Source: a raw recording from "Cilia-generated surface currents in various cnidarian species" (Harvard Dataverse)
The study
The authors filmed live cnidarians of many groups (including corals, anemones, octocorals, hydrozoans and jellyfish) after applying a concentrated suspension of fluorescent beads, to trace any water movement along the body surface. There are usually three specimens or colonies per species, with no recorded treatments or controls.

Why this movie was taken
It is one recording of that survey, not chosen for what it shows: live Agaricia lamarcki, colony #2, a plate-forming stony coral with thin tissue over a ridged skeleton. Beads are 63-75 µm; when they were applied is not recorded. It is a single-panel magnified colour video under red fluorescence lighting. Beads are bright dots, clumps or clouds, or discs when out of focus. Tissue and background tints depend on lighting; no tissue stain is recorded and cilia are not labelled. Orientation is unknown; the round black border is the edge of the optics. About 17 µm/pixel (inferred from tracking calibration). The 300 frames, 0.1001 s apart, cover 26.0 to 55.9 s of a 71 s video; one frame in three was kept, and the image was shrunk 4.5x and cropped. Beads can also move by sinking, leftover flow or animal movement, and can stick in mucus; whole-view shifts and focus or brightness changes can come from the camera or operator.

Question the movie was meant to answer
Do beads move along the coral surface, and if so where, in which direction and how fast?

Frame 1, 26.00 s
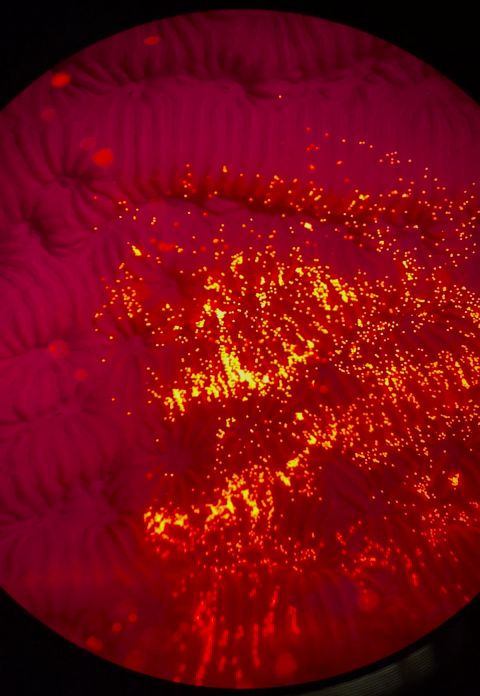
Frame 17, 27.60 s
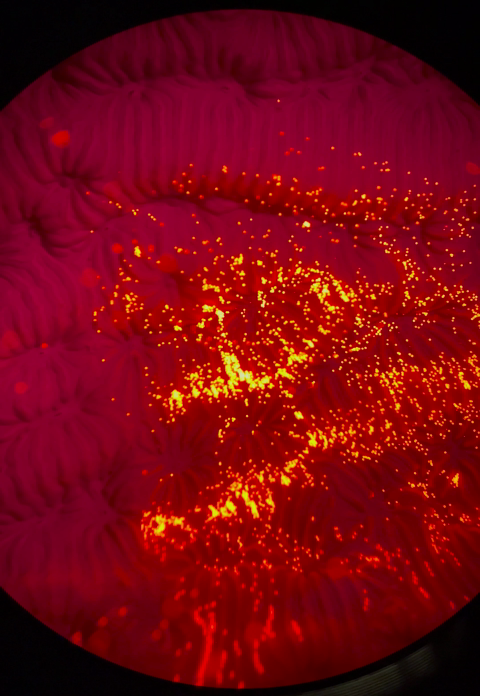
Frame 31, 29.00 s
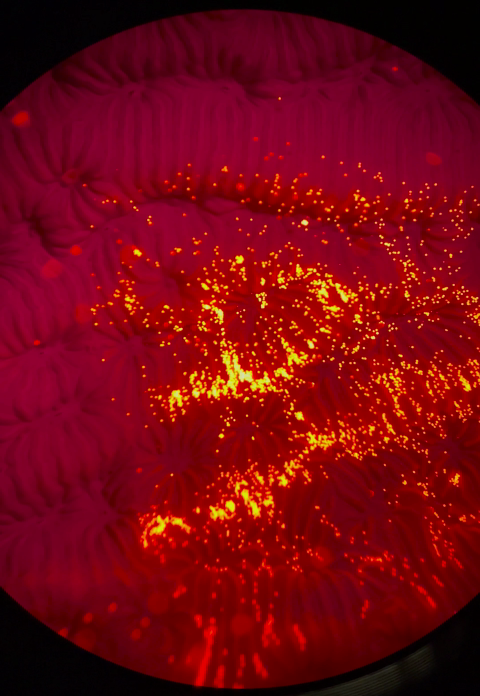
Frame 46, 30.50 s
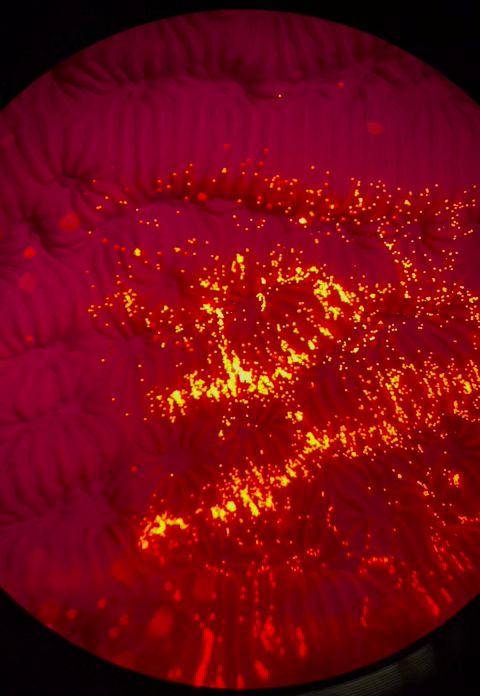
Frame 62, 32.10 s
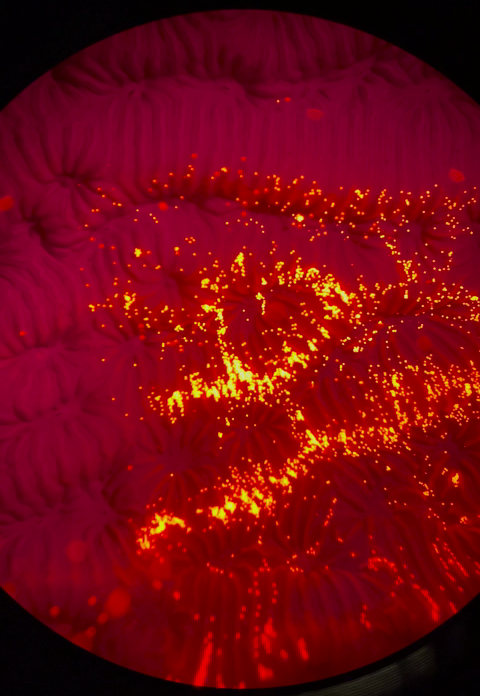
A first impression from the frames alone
Beads draw the boundaries of polyp surface-flow territories as a polygonal network with Y-junctions. Seen: a scattered bead load sharpens into narrow bands that close around nearly empty polyp fields and meet at Y-shaped junctions. The outline is clear by about frame 116 and sharper at the end. Beads near centres mostly move outward along ribs (about three in four early). Known: coral surface cilia can carry particles away from mouths. Inference: each polyp runs its own outward stream, and the bands are stagnation lines where neighbours' streams collide. The colony's surface would then be tiled into functional cleaning territories that are otherwise invisible. Bead landing pattern and relief could contribute.

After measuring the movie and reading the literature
Beads collect on lines between coral polyps
On a living plate coral, drifting beads leave the polyps and pile up on lasting lines, and on the clearest line they arrive from both sides, but most neighbouring polyps could not be shown to have a private, walled-off patch of flow.

Where loose particles go on a plate coral matters for feeding and cleaning. Here a scattered bead load gathers into lasting bands around nearly empty polyp fields. That part is seen: bead density becomes more uneven (Gini 0.75 to 0.84), beads outside the final bands fall from 1251 to 390 with little loss of bead area, and the view does not drift. Beads become scarcer near mouths; 64% of early moving steps point outward, not three in four.

The wider claim, that each polyp owns a patch bounded by meeting streams, did not pass its main test. On lines midway between neighbouring mouths, placed without using beads, flow came from both sides in only 2 of 23 pairs; in 21 it ran one way across the line. Letting the meeting point sit off-centre, 10 of 26 pairs converge, none diverge, 3 are one-way and 13 are unclear. In the second colony the counts are 0 of 25 and 5 of 24. Bands are not nearer to mouth-equidistant lines than chance readily gives in this movie (p=0.07). The Y-junction strand gives conflicting answers between tests.

What survives is narrower. On both stretches of the lower ridge, beads above run down to it and beads below run up to it at about 4-6 px/s (65-100 µm/s), stalling there; 97-98% of random lines show weaker two-sided inflow. None of 62 tracks arriving crossed, and none of 266 starting there left, though tracks are lost in clumps. Virtual beads seeded evenly also reach the bands (10% to 44%), which argues against landing pattern alone, but they use velocities from the same beads. The lower and left arc was already dense and is fed from above, so landing pattern matters there.

The cause is untested. Cilia are the likely drive, but no arrest, tilt or re-seeding was done. Rolling into hollows is weakened by near-neutral buoyancy and by beads leaving mouths, yet relief was not measured and the darkness proxy did not favour crests. The single top view hides height.

The apparent source paper, PMC13111671, already says colonial corals' currents divide the surface into territories connecting groups of polyps, citing Bouderlique et al. for Agaricia; that earlier paper could not be opened. What may be new is one measured, two-sided, particle-trapping line in one A. lamarcki colony: a modest new case of a known kind.

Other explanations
1) Rolling or settling into relief lows: also gives two-sided motion. Against: mouth zones lose beads, density 1.09 g/cm3 with salinity set near neutral. For: the source says beads adhere to the surface because of their density; relief was not measured, and tissue darkness showed beads over-represented, not depleted, in dark tissue (54% to 74% in the darkest half across frames is above area share). Not excluded, about 15%. 2) Landing pattern: final map correlates 0.69 with frame 1 and the lower/left arc was dense at the start and fed almost only from above. It likely sets part of the arc, but uniform virtual seeds still reach the bands. Sole cause about 5%. 3) Leftover bulk flow: fast leftward streaks are present and may add to the one-way pairs; it cannot make opposite motion across one line. About 3% as sole cause. 4) Mucus strands: fit clumping and non-return, may fix the bands; untested contributor. 5) Shared currents that cross polyp midlines, as the source literature describes: fits the 21 of 23 one-way midlines and can coexist with a few convergence lines.

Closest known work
Nearest opened: PMC13111671 (opened in passages). Same: bead tracking, the same species in the survey, transport barriers, away-from-mouth currents, colonial surface territories. Differs: its territories are feeding zones joining polyps; it does not, in what was read, report two-sided bead-trapping lines in A. lamarcki. What is left as new: measured opposed motion onto one ridge in one colony. Bouderlique et al. (its ref. 10; not found in PMC, not opened) is said there to map flows and FTLE in detail, with Agaricia cited to it, so it may already contain this. Yonge, Lewis and Price: not opened, known only through PMC13111671. PMC7200650 (passages opened): ciliary vortices in Porites lutea with arrested-cilia comparison; vertical mixing, not lines between polyps. PMC13319206 (passages opened): black coral ciliary flow; the words searched returned nothing on colliding streams.

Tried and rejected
Against the reading: final beads near mouth-equidistant lines, main movie p=0.07, change p=0.31 (colony #1 p=0.001 and 0.003). Bead-blind midlines: 2 of 23 and 0 of 25 significantly two-sided. Mouth-axis convergence: 10 of 26 and 5 of 24. Band lines against random lines: lower/left arc 77th, right arc 94th, colony #1 diagonal 38th and bottom 55th percentile. Arc below-side motion in frames 1-60 near zero. Thin strand: few tracks and mixed signs, one-way in the midline test (-0.55, +2.12), convergent along the mouth axis (+1.3±0.4, -2.2±0.3): unresolved. Inward steps are 36-41% overall, and in colony #1 frames 100-200 only 48% were outward. Relief proxy did not favour crests. Mouths were marked by hand, some uncertain; band lines were drawn from late beads. Could the processing make it? Shrinking merges close beads and so falls in detected beads partly reflect clumping; the one-in-three frame selection can break fast tracks; the excerpt starts at 26 s, so landing is unseen. The bands and opposed motion are visible in single frames and unaveraged tracks, so averaging or projection did not create them; a single top view hides height.

